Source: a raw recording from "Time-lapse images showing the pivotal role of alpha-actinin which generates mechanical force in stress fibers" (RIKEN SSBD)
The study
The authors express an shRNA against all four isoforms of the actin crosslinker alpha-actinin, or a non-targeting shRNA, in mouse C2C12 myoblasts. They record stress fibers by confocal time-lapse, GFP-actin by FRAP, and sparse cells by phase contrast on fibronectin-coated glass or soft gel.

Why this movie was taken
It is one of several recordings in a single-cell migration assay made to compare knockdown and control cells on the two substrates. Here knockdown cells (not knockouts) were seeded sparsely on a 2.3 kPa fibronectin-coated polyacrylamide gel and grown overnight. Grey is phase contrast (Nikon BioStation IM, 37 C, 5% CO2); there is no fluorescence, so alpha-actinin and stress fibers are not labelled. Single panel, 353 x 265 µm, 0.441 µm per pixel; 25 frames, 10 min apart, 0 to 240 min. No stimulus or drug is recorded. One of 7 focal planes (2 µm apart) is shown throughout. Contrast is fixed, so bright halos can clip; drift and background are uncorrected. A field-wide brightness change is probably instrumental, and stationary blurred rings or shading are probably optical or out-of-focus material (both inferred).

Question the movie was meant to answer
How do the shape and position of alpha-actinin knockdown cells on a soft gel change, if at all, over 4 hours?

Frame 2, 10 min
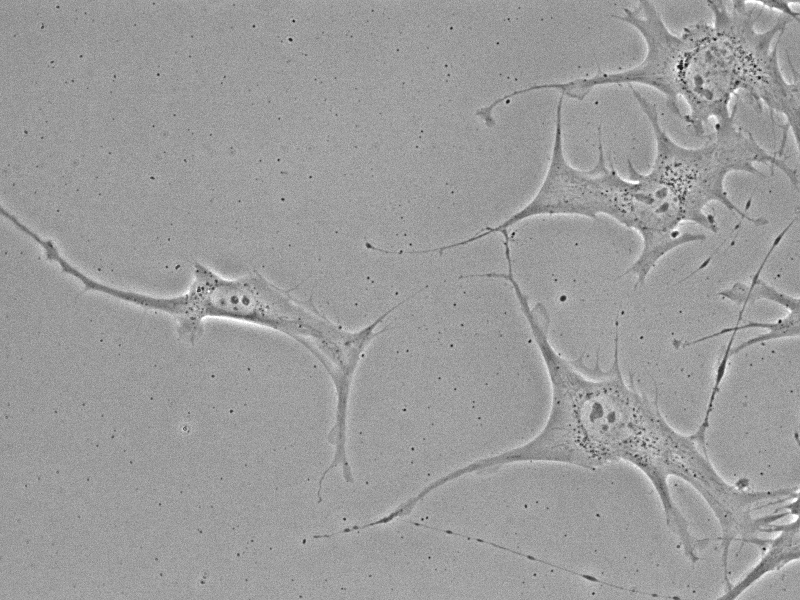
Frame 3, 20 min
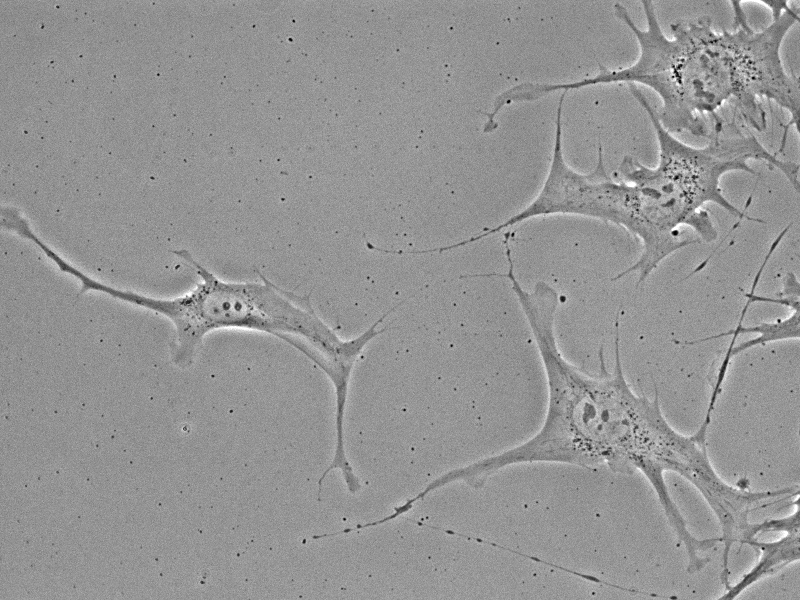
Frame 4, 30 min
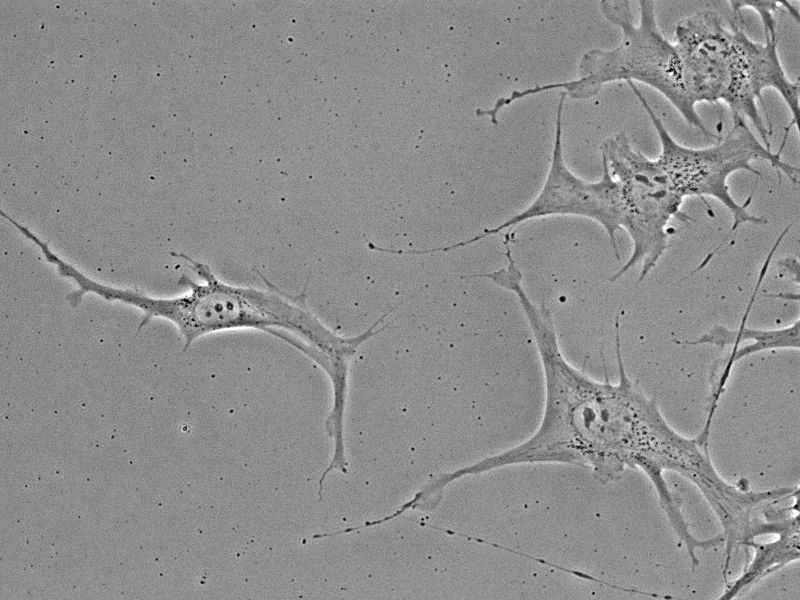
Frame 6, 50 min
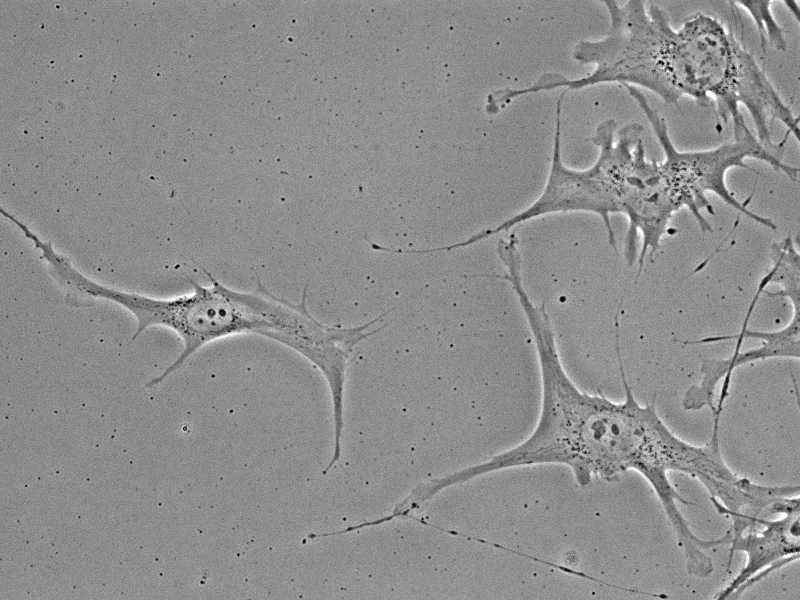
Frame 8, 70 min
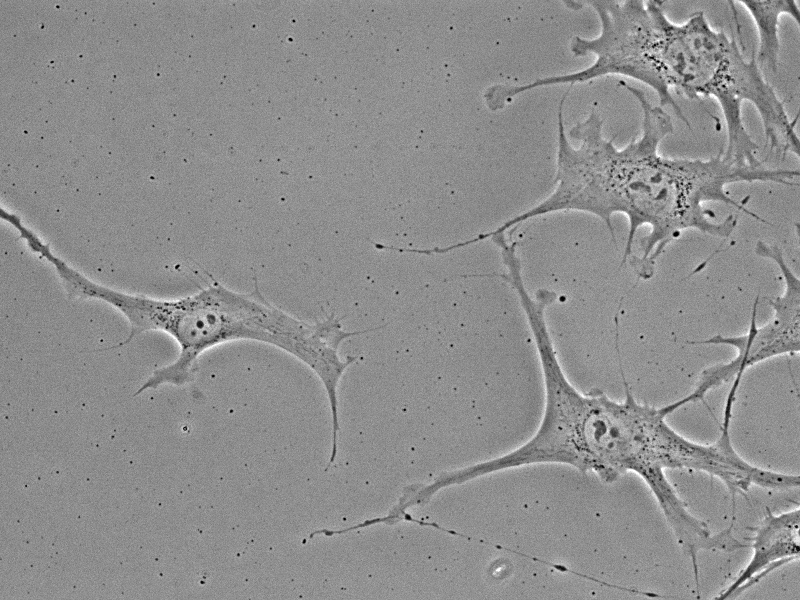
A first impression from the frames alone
Fans recur at one site on one arm about every 25 min, often with the tip filling 10 min later. Frames: a side fan lies beside the same fixed particle at 20, 40, 70, 100 and 120 min and is absent or much reduced there at 30, 50, 80-90 and 110. That gives intervals of 20-30 min, or about 2.4 per hour. The tip is broad in the following frame most clearly at 30, 50, 110 and 130 min. From 130-150 the site keeps only a small spur, so the rhythm fades. Knowledge: the notes cite growth-cone-like actin waves in neurons at two to three per hour. Inference: the arm may have a local quasi-periodic source of actin waves with a preferred launch site and side, which is more specific than fans appearing at random. The notes described travelling fans but not this repeated site or interval.

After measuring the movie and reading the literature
Thin fans reappear on one cell arm
One muscle precursor cell with little alpha-actinin on a soft gel pushed out a thin membrane fan five times in about the same zone of one arm, but a regular rhythm was not shown, its cause is untested, and none of five other movies showed the same series.

A regular rhythm was not shown, the mechanism was not tested, and the series was seen in 1 arm of 1 cell and in 0 of 5 other movies. What remains is a real but modest observation.

The upper arm of the large cell puts out side fans in one zone at 20, 40, 70, 100 and 120 min, 5 of 5 as listed. With the particle masked, reach in the 38-46 um band is 7-14 um at those times and 2-5 um at 30, 50, 60, 80, 110 and 130 min. That band was chosen after seeing the fans. The adjacent inner band does not alternate, and in the wider average only the 40, 70 and 100 min fans stand out; 20 and 120 min rest mainly on the eye. 

Projection or averaging did not make the fans: one focal plane is used throughout, frames are separate, and the field shifts by under 0.4 px after frame 1. Excerpting does matter to the rhythm. The first reader's list leaves out a lower precursor at 10 min and smaller protrusions at 90, 140-150 and, beyond its last frame, 180 min. A fan shorter than 10 min could also be missed. Shuffling finds no period, and the gaps are ordinary (17%) if fans cannot fall in adjacent frames.

The tip's dark area rises in the frame after 5 of 5 fans. The 10-min correlation is 0.51-0.68 with p of 0.004-0.032, but after allowing for four lags the masked version is borderline, and another tip measure gave -0.51. Outward travel at about 2.5 um/min is therefore only a suggestion.

I infer that ordinary lamellipodial fans or waves reopen where arm shape or adhesive remnants favour them. Local lamellipodial cycles beside filopodial adhesions are known, including on soft gel. Spurs are clear in 4 of 6 gap frames but weak at 60 and 80 min, which counts against a persistent spur as memory. The particle may anchor fans; the first fan did not reach it, and other arms make fans too. One control tail has a travelling fan, so nothing links this to alpha-actinin loss.

The nearest paper opened reports cyclic actin waves with lateral protrusions in elongated cells including C2C12 on fibres; neurons make about 2.6 waves per hour. Only the reuse of one zone on a flat gel is left as new. The source paper could not be found; its record says nothing of this.

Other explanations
1) Particle or local gel feature anchors fans: fans and spurs reach toward the dark particle at (562, 299) px and the 130-min spur appears to touch it. Against: the 10-min fan lies lower, and other arms make fans without an obvious large particle. Only one such particle is available, so not excluded; about 0.2. 
2) Fans at stochastic times with a short refractory gap and no site memory: timing fits (17%; null spectra); place clustering in one arm is not tested against chance; about 0.15. 
3) True local oscillator near 25 min: gaps fit, tests null but weak with 15 points; about 0.05. 
4) Aliasing of faster cycles by 10-min sampling: about one-minute lamellipodial cycles are known; affects the interval, not the site; about 0.1. 
5) Drift, focus or display artefact: the field shifts below 0.4 px after frame 1 and empty patches are flat apart from one excursion at 170 min, so this does not explain the fans. 
6) Effect of alpha-actinin loss: untested; no rates were compared, and a control tail has a travelling fan.

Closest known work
Nearest opened: PMC7374753 (passages). Same: cyclic actin waves along elongated cells including C2C12, with ruffles giving lateral protrusions. Differs: suspended fibres, no knockdown, no fixed-site series in the passages read. Left as new: only the reuse of one zone in one arm on a flat soft gel. It cites Guetta-Terrier 2015 (protrusive waves on nanofibres), which a title search did not return. 
PMC13538037 (opened, passages): neuronal actin waves 2.6 +/- 0.7 per hour, 25 +/- 7.5 min between extension and retraction phases. Same nominal rate; differs in cell type, soma origin and labelled actin. 
PMC5372798 (opened, passages): wave interval set by proximal neurite width; mentions waves in non-neuronal cells on nanofibres. 
PMC4167701 (opened, passages): local lamellipodial cycles beside filopodial adhesions, restored locally on soft gel; cycles are about a minute, not 25 min. 
PMC8185649 (not opened): WAVE complex at saddle curvature. 
PMC4805541 (not opened): actin waves widen neurite shafts.

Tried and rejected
Darkness-only width mask: failed because grey fans nearly match background. Deviation from the temporal median: contaminated by arm-edge and tip movement, missed 20 and 120 min, and gave no tip lag. First particle-contrast check used the wrong row; relocated to (562, 299) in a check and masked in a check. Periodicity by autocorrelation and spectrum: null, with low power. Tip correlation at lags -10, 0 and 20 min: r between -0.06 and 0.27. Frame-difference tip correlation at 10 min: r = 0.39-0.57, no p value. Reach map of the lower-left arm: no comparable fixed-site series by eye, although fans there are visible. Not run: a chance test for spatial clustering, and fan rates in knockdown versus control; no calls remained.

